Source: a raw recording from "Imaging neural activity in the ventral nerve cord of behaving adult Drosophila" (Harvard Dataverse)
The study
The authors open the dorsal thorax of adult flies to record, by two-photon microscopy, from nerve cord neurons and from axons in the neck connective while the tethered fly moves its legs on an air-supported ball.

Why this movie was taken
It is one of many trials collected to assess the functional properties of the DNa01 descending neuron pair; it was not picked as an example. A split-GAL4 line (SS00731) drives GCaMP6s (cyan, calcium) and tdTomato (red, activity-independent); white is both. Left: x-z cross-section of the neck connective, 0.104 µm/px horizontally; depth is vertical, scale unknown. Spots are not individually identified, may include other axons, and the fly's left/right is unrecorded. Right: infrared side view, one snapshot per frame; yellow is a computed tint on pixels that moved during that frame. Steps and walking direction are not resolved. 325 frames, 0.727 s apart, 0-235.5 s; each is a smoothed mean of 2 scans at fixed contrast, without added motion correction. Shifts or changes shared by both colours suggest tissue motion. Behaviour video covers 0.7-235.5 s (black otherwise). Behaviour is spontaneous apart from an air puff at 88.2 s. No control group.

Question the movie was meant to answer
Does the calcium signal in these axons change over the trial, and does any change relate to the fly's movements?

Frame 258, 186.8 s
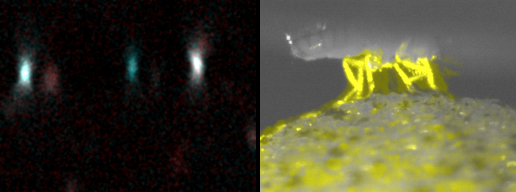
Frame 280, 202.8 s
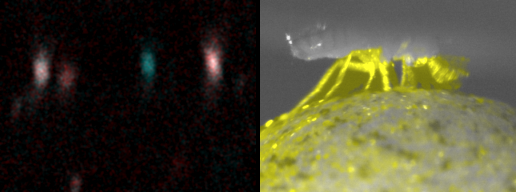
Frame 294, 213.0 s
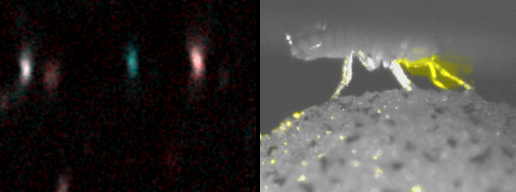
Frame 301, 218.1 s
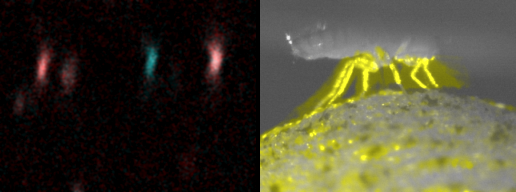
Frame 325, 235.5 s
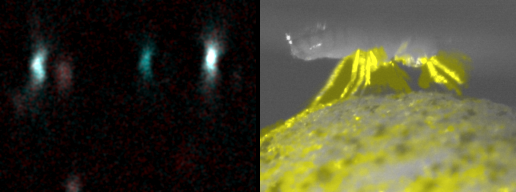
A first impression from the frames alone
The far candidate stays near its resting balance for many seconds of vigorous walking while its partner is strongly elevated. Seen: at 221.7 s the legs and ball move strongly. The axon beside the dim neighbour is clearly GCaMP6s-rich, while the far axon is tdTomato-dominated; by 228.2 s both are GCaMP6s-rich. At 13.1 s the imbalance is reversed during movement, so unequal expression or indicator speed does not explain it. Established in other work: right-left DNa01 firing differences relate to steering. Inference: one DNa01 neuron can stay nearly quiet during walking, so bilateral activity is not required. A sustained turn, possibly with inhibition of one side, could produce the state.

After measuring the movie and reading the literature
One steering axon lags while its partner fires
In one seven-second walking bout, one of a fly's two presumed steering axons was strongly active while the other stayed low but not silent, an imbalance of the kind already linked to turning, although turning could not be measured here.

What could not be tested comes first. Whether the fly was turning in this bout is unknown: ball yaw was not available, and my attempt to read it from ball texture failed its own control. The steering account below therefore rests on published work.

The imbalance itself is real. From 219.6 to 226.1 s the axon beside the dim neighbour averages a calcium-to-reference ratio of 1.49 and the far one 0.49; within two frames the far one then joins its partner near 1.27. The red reference and a third, GCaMP-rich spot hardly change, and four ways of reading the pixels agree. Averaging, smoothing or tissue motion would not alter one colour in one axon for ten frames.

Near-quiet is too strong. In 10 of 10 frames the far axon is below its walking median, but in 10 of 10 it is also above twice its resting floor. Allowing for indicator decay, its drive was a little under half its walking average. What follows is that equally high activity on both sides is not required for walking in this bout; it does not follow that one neuron can be quiet.

Imbalance is common but usually briefer. Strongly one-sided walking frames number 62 of 863 across four movies and two flies, and occur in all four. Runs of at least four frames occur in two of the three other movies, and none lasts as long as this one; one of them starts after an air puff. One-sidedness also appears while standing, in 7 of 61 standing frames of this trial, where the near axon decays more slowly than the far one. That speaks against a purely walking-bound account.

Behaviour did differ across the switch. The forelegs reached less far during the one-sided phase (0.09 against 0.29), with ball tint unchanged. No other placement of the same windows in this trial matched that step (0 of 80, overlapping), but I looked at eight regions, and the leg association was absent in the same fly's second trial.

The nearest paper is the source itself: weak left-right correlation of these neurons, and side-specific turning. Later work shows that the right-left difference relates to rotational velocity and that DNa01 predicts sustained, low-gain steering. A seven-second one-sided bout fits that description. Inhibition of one side is untested here, as are cell identity and left or right.

Conclusion: a genuine asymmetry, overstated as near silence, most likely an ordinary steering bias and known in kind. Only this single-bout description is new. The archived optic-flow yaw trace would settle the cause.

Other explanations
1. Motion, focus, saturation or display artefact: about 2%. Against: stable red and middle spot; four readouts agree.
2. Fixed expression or indicator-speed difference: about 2%. Against: the far axon reaches 1.25-1.41 seconds later; other bouts have the opposite sign.
3. One spot is not DNa01: about 8%. For: spots not individually identified. Against: they are the two brightest dual-labelled spots and both follow walking.
4. Imbalance tied to a leg or body manoeuvre, or to a slow internal state, not to yaw: about 18%. For: foreleg difference with unchanged ball tint; also the imbalance occurs while standing (7 of 61 standing frames in the main trial): at 154-158.5 s near decays slowly from 1.24 to 0.72 while far falls from 0.35 to 0.17. Against: published relation to rotation.
5. Far axon truly silent during this bout: under 5%. Against: 10 of 10 frames above twice the floor and non-zero estimated drive. In its favour in general: one side <0.1 and the other >0.5 of range does occur in 12 of 863 walking frames across four movies, possibly at bout edges; I did not examine those one by one.

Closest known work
Nearest, passages read: PMC6197219, same line, preparation and dataset; weak left-right correlation and side-specific turning. Differs: event averages, no single sustained bout in the text read.
PMC12279373 (passages read): DNa01 predicts sustained low-gain steering; dual DNa01 recordings relate rotation to right-left rate difference; see-saw excitation/inhibition developed mainly for DNa02. Differs: electrophysiology.
PMC12778575 (passages read): DNa01 calcium (same hemidrivers) in 10 flies; right-left difference linearly correlated with rotational velocity in walking. Differs: yaw measured.
PMC9605690 and PMC4894755: title and opening only, not opened.
Left as new: only the single-bout description, about 7 s one-sided with the low side above rest, without yaw.

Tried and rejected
Ball rotation axis from tint streaks and motion blur: independent yaw estimates agreed at only rho 0.14, 0.00, 0.20, 0.40, so the test is void. Nearly all of its correlations with the axon difference were null; in 1443 the tint-based estimates reached yaw rho -0.16 (p 0.037) and roll 0.23 (p below resolution) for deconvolved difference, but these were not repeated by the blur estimate or in other movies and I do not use them.
Regional leg tint: foreleg tint against near-minus-far rho -0.21 in main, -0.01 in the same fly's other trial; foreleg reach -0.16 and -0.09. Not replicated.
Projection, averaging and excerpting: two-scan averaging and smoothing blur at most neighbouring frames and cannot make a 10-frame, one-colour, one-axon difference; tissue motion within a scan distorts or splits spots but in both colours. About 20% of far-box green pixels are at the black limit at rest and 23.5% in the bout, so absolute ratios are approximate, without affecting the ordering. The window was chosen because it looked imbalanced, so its size is an upper example, not typical.
Decay fits at stops scattered (far 1.9-3.4 s; near 2.2-4.1 with one at 12.9), so drive values are approximate.
My earlier statement that near stays at 0.7-0.8 while standing was wrong and is corrected.

